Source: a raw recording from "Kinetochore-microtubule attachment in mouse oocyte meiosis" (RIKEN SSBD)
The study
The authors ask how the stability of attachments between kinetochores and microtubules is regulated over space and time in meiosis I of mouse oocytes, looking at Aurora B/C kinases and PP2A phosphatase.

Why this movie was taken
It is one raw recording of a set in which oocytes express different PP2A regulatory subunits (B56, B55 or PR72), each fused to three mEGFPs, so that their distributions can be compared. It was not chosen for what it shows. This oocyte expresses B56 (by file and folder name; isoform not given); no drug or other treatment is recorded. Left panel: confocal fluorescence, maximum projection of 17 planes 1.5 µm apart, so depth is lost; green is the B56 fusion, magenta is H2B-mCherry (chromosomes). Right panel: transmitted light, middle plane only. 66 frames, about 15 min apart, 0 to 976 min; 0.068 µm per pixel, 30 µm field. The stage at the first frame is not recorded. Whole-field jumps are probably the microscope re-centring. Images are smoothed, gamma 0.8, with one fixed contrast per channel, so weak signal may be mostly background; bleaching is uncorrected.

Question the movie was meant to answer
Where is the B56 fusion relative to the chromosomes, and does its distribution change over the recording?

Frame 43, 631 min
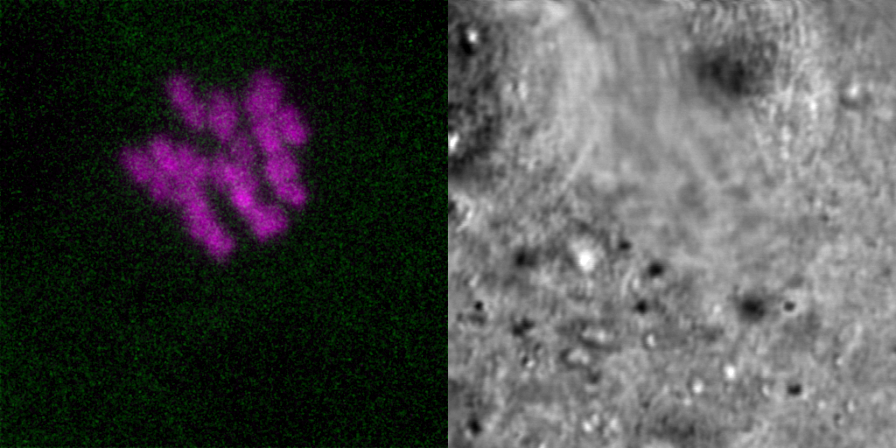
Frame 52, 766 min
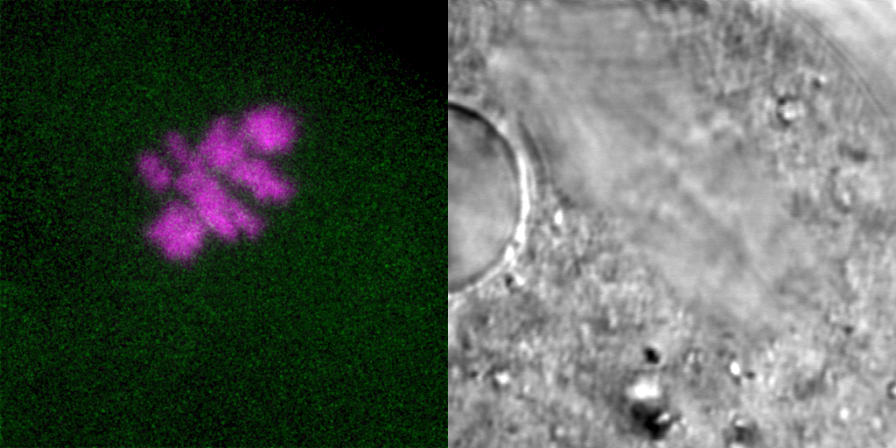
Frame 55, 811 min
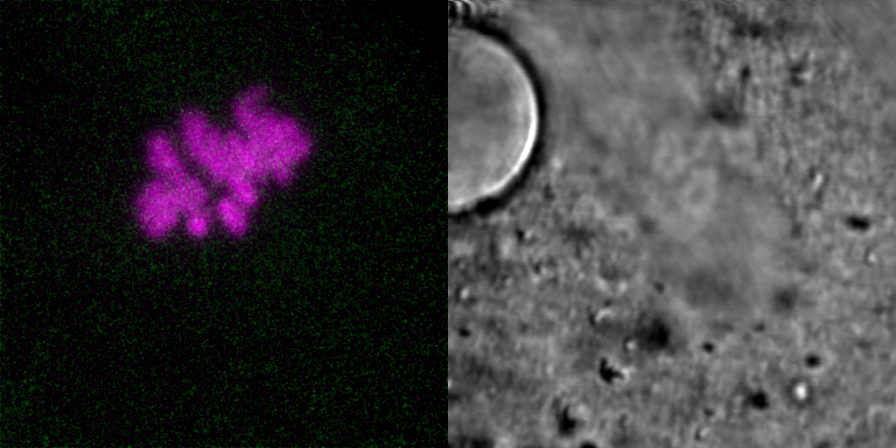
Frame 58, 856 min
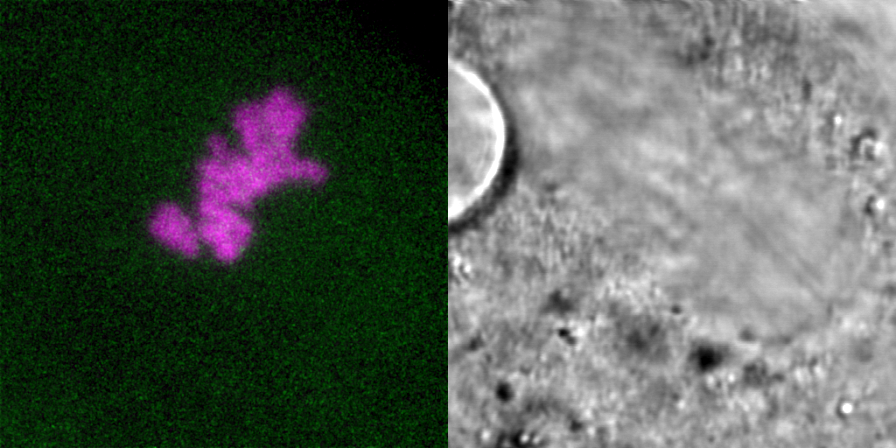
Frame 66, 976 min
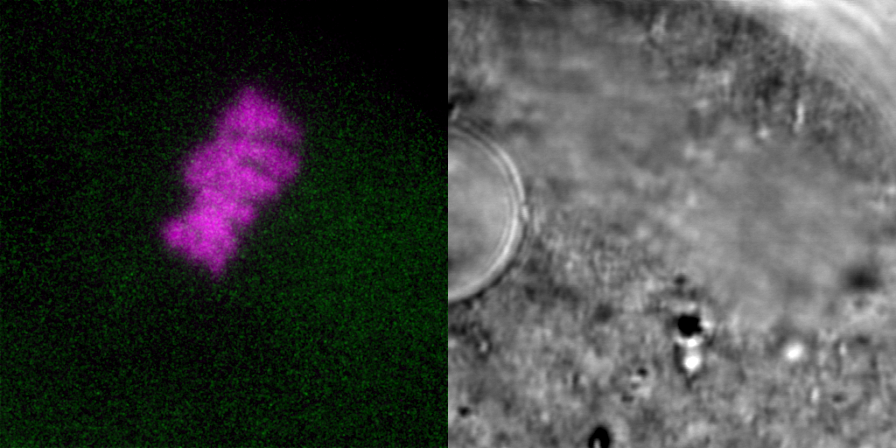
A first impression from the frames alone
B56 accumulates on meiosis II chromosomes as a stripe narrower than the chromatin, without a matching meiosis I enrichment. Seen: B56-3mEGFP begins to follow the chromatin at about 631 min and is a clear band from 691 min to the end. It tightens at 841 min and bends with the chromosomes at 856 min. Meiosis I bivalents, with equal or stronger H2B signal, show no foci. Known: Sgo2 brings PP2A-B56 to centromeres, and Sgol2 lies between sister kinetochores at metaphase II. Inference: pericentromeric loading rises in meiosis II, either because more binding sites form or because the aligned centromeres now add up in projection. According to the summary, one other B56 oocyte shows kinetochore-like foci in meiosis I, so weak signal is a live alternative.

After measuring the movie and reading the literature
B56 phosphatase subunit builds up on meiosis II chromosomes
In three of four mouse oocytes filmed, a fluorescent PP2A phosphatase subunit (B56) built up slowly on the chromosomes in the hours after the first meiotic division, and in the two of these with a plate seen edge-on it was concentrated towards the plate's middle; where exactly on the chromosome it sits, and what brings it there, were not tested.

PP2A with a B56 subunit stabilises microtubule attachment at kinetochores and, with shugoshin, protects cohesin at centromeres. The source abstract reports progressive recruitment to kinetochores in meiosis I. The first reader saw B56 on meiosis II chromosomes as a stripe narrower than the chromatin, without meiosis I enrichment.

What could not be tested comes first: there is no centromere marker, raw plane or binding mutant, so neither B56 per centromere nor its recruiter is known.

The meiosis II rise is real in 3 of 4 B56 oocytes. In the main movie, excess on chromatin is 0.6 in mid meiosis I, about 3 before anaphase, then 2, 7 and 12 in the following hours; L6 reaches 31 and L2 45. The fourth, L19, misdivided, has the brightest cytoplasm and stays near 3 late on. The one B55 oocyte shows none, but ends about 280 min after anaphase I, before the largest rise.

Bleed-through is unlikely: similarly bright H2B in meiosis I, B55 and L19 gives little green. In the 2 oocytes seen edge-on, green is narrower than H2B: 3.3 against 4.5 µm in main, while simulated bleed-through gives 4.45 µm. Mouse chromosomes are telocentric, so centromeres should lie near the plate centre (established knowledge). Yet the plate edge keeps 63-74% of the core's green per H2B, so the signal is broad and the pericentromere is an inference.

Could projection have made it? Aligned chromosomes stack, but excess per H2B unit also rises, and L6 chromosomes lie apart with patches inside them. Depth may hide meiosis I signal in main, where background is clipped to black; in L2 the meiosis I background is brighter, yet not enriched on chromatin.

Several measurements go against a simple story. L6 has kinetochore-like foci in meiosis I, as the abstract describes, so 'without meiosis I enrichment' fails in 1 of 4; its foci density in meiosis II is no higher. Excess dips in the last frames of all three rising oocytes, and L19 shows a brief early excess. Cytoplasmic signal rises in L6.

The likeliest cause is renewed shugoshin-based loading: the nearest paper opened says Sgo2 leaves at meiosis I exit and returns at high levels towards metaphase II, and human metaphase II chromosomes carry PP2A with SGO2. PP2A-A falls in aged mouse eggs. What remains new is a live, hours-long B56 rise, for which I found no print in ten searches; the source paper could not be read. I score it a modest extension of known biology.

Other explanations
1. mCherry spill-over, about 5%. Against: L2 and L6 MI H2B of 97-131 gives excess of about -2 to +1 before late MI, while MII H2B of 95-151 gives 31-45; B55 L3 and L19 have bright H2B and little or no excess; green is narrower than a spill-over template.
2. Stacking in projection as the main cause, about 10%. Against: excess per H2B unit also rises, and L6 chromosomes are spread apart. It can add contrast in main and L2.
3. Depth or optical access as a contributor to the MI/MII difference, about 20%. For: main MI is dim and clipped. Against: L2 background is brighter in MI (38-52) than in late MII (32), yet only MII is enriched.
4. More fusion protein with time, about 20%. For: ring signal rises in L6 (24 to 37) and a little in main (13 to 18). Against: it does not rise in L2 (38 to 32), and L19 has the highest ring (100) without a comparable rise.
5. Ageing or light damage giving non-specific chromatin binding, about 15%. For: broad signal, latest frames strongest. Against: B55 L3, but it ends before the largest rise, so this control is incomplete.

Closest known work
Nearest opened: PMC12436617 (passages): Sgo2 is displaced at MI exit and recruited again at high levels towards metaphase II, citing earlier work. Same stage and same direction; Sgo2, not live B56. Left as new: a live B56 time course showing a gradual rise over hours in 3 of 4 oocytes.
PMC7617652 (passages): human oocytes, PP2A co-localised with SGO2 at metaphase II pericentromeres and in MI spreads; fixed.
PMC8967304 (passages): mouse MII eggs, PP2A-A at centromeres, lower in 12 h aged eggs; other subunit, opposite direction, older eggs.
PMC7072534 (review passages): B56 at MI kinetochores (Yoshida 2015) and at centromeres through Sgo2.
PMC8629431, PMC8013787 (passages): SGOL2-PP2A and deprotection in MII; no B56 time course in the passages read.
PMC6398977 (abstract only): B56 isoforms split between centromere and kinetochore in mitosis.

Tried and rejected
Spill-over: comparison across divisions and fusions and a simulated template, rejected. Noise-driven narrowing: the simulation gives 4.45 µm, rejected. Foci detector in main MI: 3.6 per 10,000 px inside versus 1.7-3.2 in the ring, no convincing foci; it does find L6 MI foci (10.2 versus 0.7). H2B display saturation: at most about 1.5% of mask pixels. Not run: B56 per centromere, width in L6, the second B55 and PR72 movies (movie limit reached), raw planes (not available). The green crescent and bright round green object near the polar body were not analysed.

